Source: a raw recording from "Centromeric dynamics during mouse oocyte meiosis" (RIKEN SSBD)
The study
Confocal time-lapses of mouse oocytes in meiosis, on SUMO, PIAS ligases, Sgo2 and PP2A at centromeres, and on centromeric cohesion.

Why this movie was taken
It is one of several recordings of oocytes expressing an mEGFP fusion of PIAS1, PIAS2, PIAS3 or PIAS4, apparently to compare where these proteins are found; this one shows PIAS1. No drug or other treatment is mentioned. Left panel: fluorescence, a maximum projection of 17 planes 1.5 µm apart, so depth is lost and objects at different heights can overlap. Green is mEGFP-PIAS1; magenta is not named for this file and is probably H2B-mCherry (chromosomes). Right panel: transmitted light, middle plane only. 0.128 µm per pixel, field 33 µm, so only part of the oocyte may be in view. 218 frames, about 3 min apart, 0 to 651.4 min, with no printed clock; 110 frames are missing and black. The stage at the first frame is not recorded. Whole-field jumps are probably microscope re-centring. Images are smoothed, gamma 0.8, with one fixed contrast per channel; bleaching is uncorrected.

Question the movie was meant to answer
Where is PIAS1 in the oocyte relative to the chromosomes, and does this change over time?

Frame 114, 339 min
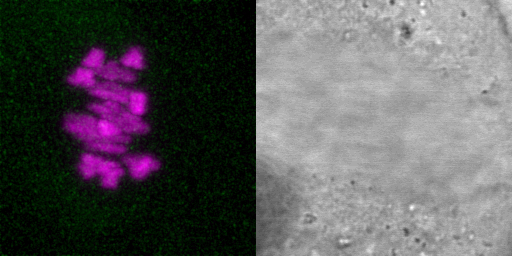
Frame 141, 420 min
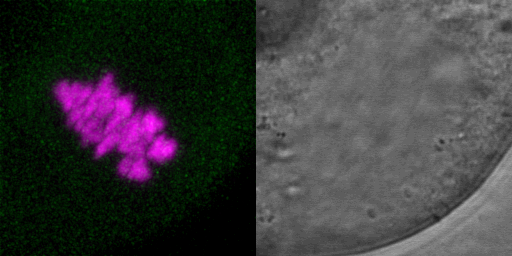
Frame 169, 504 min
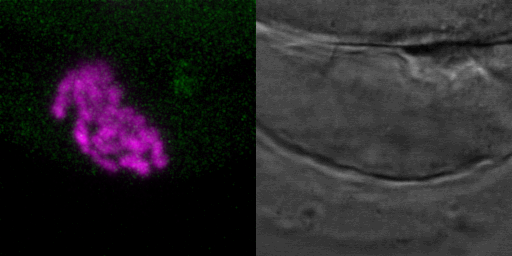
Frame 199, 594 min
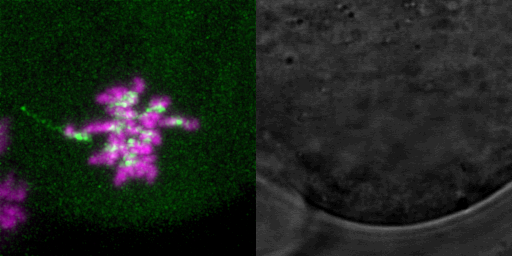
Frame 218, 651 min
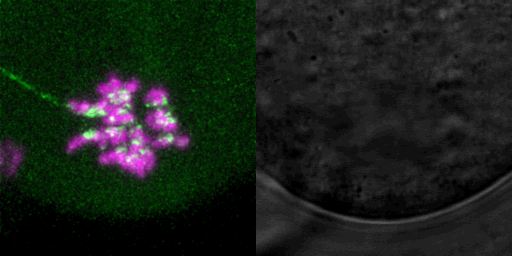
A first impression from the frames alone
A single PIAS1-coated, H2B-negative thread is attached to the arm tip of one dyad. Seen: a thin, beaded, straight mEGFP-PIAS1 line without detectable H2B leaves one dyad. At 594 min it ends in a bead inside the field after about 6-7 µm; at 630 and 651 min it leaves the field after about 8 and 10 µm. The earlier notes saw it first at 567 min, running toward polar-body chromatin. It meets the outer tip of the dyad, while the bright focus (presumed centromere) sits about 3 µm inward. No other linear structure is labelled, which argues against general microtubule binding. Established: in anaphase I centromeres lead and arms trail, so an unresolved link between homologs should join arm tips, and ultrafine DNA bridges in mitotic cells lack histones. PIAS-family ligases and SUMO act on topoisomerase II, and the bridge translocase PICH binds SUMO. Inference: this could be a homolog-homolog DNA link that survived anaphase I and polar body extrusion for at least 140 min and is coated by a SUMO ligase. One microtubule bundle, a membrane nanotube or an overexpression artefact remain possible. The far end is unseen, and by 651 min it no longer points at the visible polar-body chromatin.

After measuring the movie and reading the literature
Histone-free PIAS1 thread on one egg chromosome
In one of six mouse egg recordings, a thin thread carrying the SUMO ligase PIAS1 but no detectable histone ran from the tip of one chromosome after the first polar body formed; what it is made of was not tested, and a stretched DNA link is only one possibility.

No test in this dataset can say what the thread is made of: there is no DNA, tubulin, membrane or bridge-protein label, no drug and no z-stack. What follows separates what is seen from what is guessed.

Seen. After the first polar body formed, one dyad in 1 of 6 oocyte movies carries a thin, beaded, nearly straight thread marked by mEGFP-PIAS1. It is present in 16 of 16 readable frames from 567 to 651 min and in none of the 4 readable frames just before. Its green signal exceeds background by 14 to 63 grey levels against a control scatter of 0.7-3.4; its red signal is within 0.5 level of background, while chromatin exceeds 110. It meets the outer tip of the dyad, and the bright PIAS1 focus lies 1.9-3.8 µm inward in 10 of 14 frames. The dyad protrudes on that side.

Projection. Maximum projection cannot make a moving line, but it can fake contacts. The attachment could in principle be overlap, although thread and dyad move together; the polar-body chromatin touching the lower-left dyads at 543 and 552 min could well be. Length changes may be tilt. Missing frames hide the moment when the thread appears.

Inferred. A DNA tether to polar-body chromatin is the best single reading, about 0.42. It fits the tip attachment, the lack of histone, and the first direction: 14-17 degrees from polar-body chromatin in 2 frames, with the end within 1.2-2.3 µm in 4. Much speaks against it. At 561 min the two chromatin masses are already apart and no thread is seen. None is seen in anaphase I. The angle is 50 degrees at 585 min and 70-101 later; in 10 of 10 later frames the end is 3.8-9.9 µm from visible polar-body chromatin. The far end is never seen on chromatin.

A single fibre binding PIAS1 (0.28) fits the PIAS signal at the cleavage region in other oocytes and the geometry at 579 min. A filament of overexpressed PIAS1 (0.20) fits the sudden appearance, brightening and bead-like end.

It repeats in 0 of 5 other movies, of which only one is a comparable PIAS1 oocyte with a long meiosis II. PIAS3 L4 has an H2B-positive strand into the midbody, a different object.

The source paper was not found. The nearest paper opened, PMC6226235, describes histone-free bridges in mitosis. New here is only the sight of PIAS1 on such a thread in one egg.

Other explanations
1. Single microtubule bundle or midbody-derived fibre that binds PIAS1, about 0.28. For: PIAS signal at the cleavage/midbody region in L10 and PIAS3 L4 and a faint patch here at 162-172; at 194 the set is elongated across the thread, which fits the spindle axis. Against: no other fibre marked; joins the tip away from the bright focus; still 7.5-9.2 µm in projection when the set's outline is rounder (minor/major axis 0.62 at 194, 0.77-0.86 in 208-218). The outline is only a rough guide to spindle direction. No tubulin or nocodazole test.
2. Filament or aggregate of overexpressed PIAS1, about 0.20. For: absent at 188, brightens from 14 to 37-63, bead-like end at 199, length 3.6 to at least 8.5 µm from 203 to 208, one oocyte. Against: already 7.5 µm and dim when first seen; the dyad protrudes. Growth and tilt cannot be separated in a projection. No expression-level or endogenous-PIAS1 test.
3. Membrane tube or cytokinetic-bridge remnant touching the dyad, about 0.08. For: polar body adjacent. Against: no cell-surface labelling seen in this movie. No membrane test; the boundary maps were inconclusive.
4. Imaging artefact, below 0.02. Against: moves and turns with the dyad in 16 frames.

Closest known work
Nearest opened: PMC6226235 (passages). Ultrafine bridges are long fine threads, devoid of histones, seen through PICH, BLM or RPA; classes include telomeric and recombination bridges. Same: thin, histone-free, joined to a chromosome. Differs: sister chromatids in mitosis, with bridge proteins shown; here none was tested.
PMC8565832 (opened, passages): PICH has SUMO-interacting motifs; PIASy SUMOylates PICH and topoisomerase II in mitosis. Differs: PIASy is described at centromeres, not as a bridge coat; no oocyte in the passages read.
Abstracts only: PMC10497417, SUMO and catenanes in proliferating cells; PMC4207608, homolog threads and topoisomerase II in Drosophila oocytes; PMC3338505 and PMC4686863, PICH, BLM and topoisomerase II in mitosis.
Left as new: the sight of mEGFP-PIAS1 on an H2B-negative thread from one meiosis II dyad, in one oocyte. That it is a DNA bridge is not shown.

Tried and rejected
- Automatic ridge search: found the known thread in 9 of the 16 frames that show it and gave 0 hits in the 4 frames before; 1 hit in 30 earlier frames (155, away from meiosis II); 0 of 20 in L3 and 0 of 9 in L2. In L10, PIAS3 L4 and PIAS2 L1 it gave 19 of 56, 30 of 101 and 11 of 101 hits; their positions were not individually checked, and cortex, midbody and noise are bright there, so these counts are not used. Spaced frames of L10 and PIAS3 L4 inspected by eye show no thread from a dyad, but a thread seen only between them could be missed.
- Cell-boundary maps to see whether the thread enters the polar body: inconclusive.
- Length over time as growth: confounded by tilt.
- Thread in anaphase I: none at 146-153.
- Stopped: the same dyad was not tracked individually through the missing frames 186, 187 and 189.

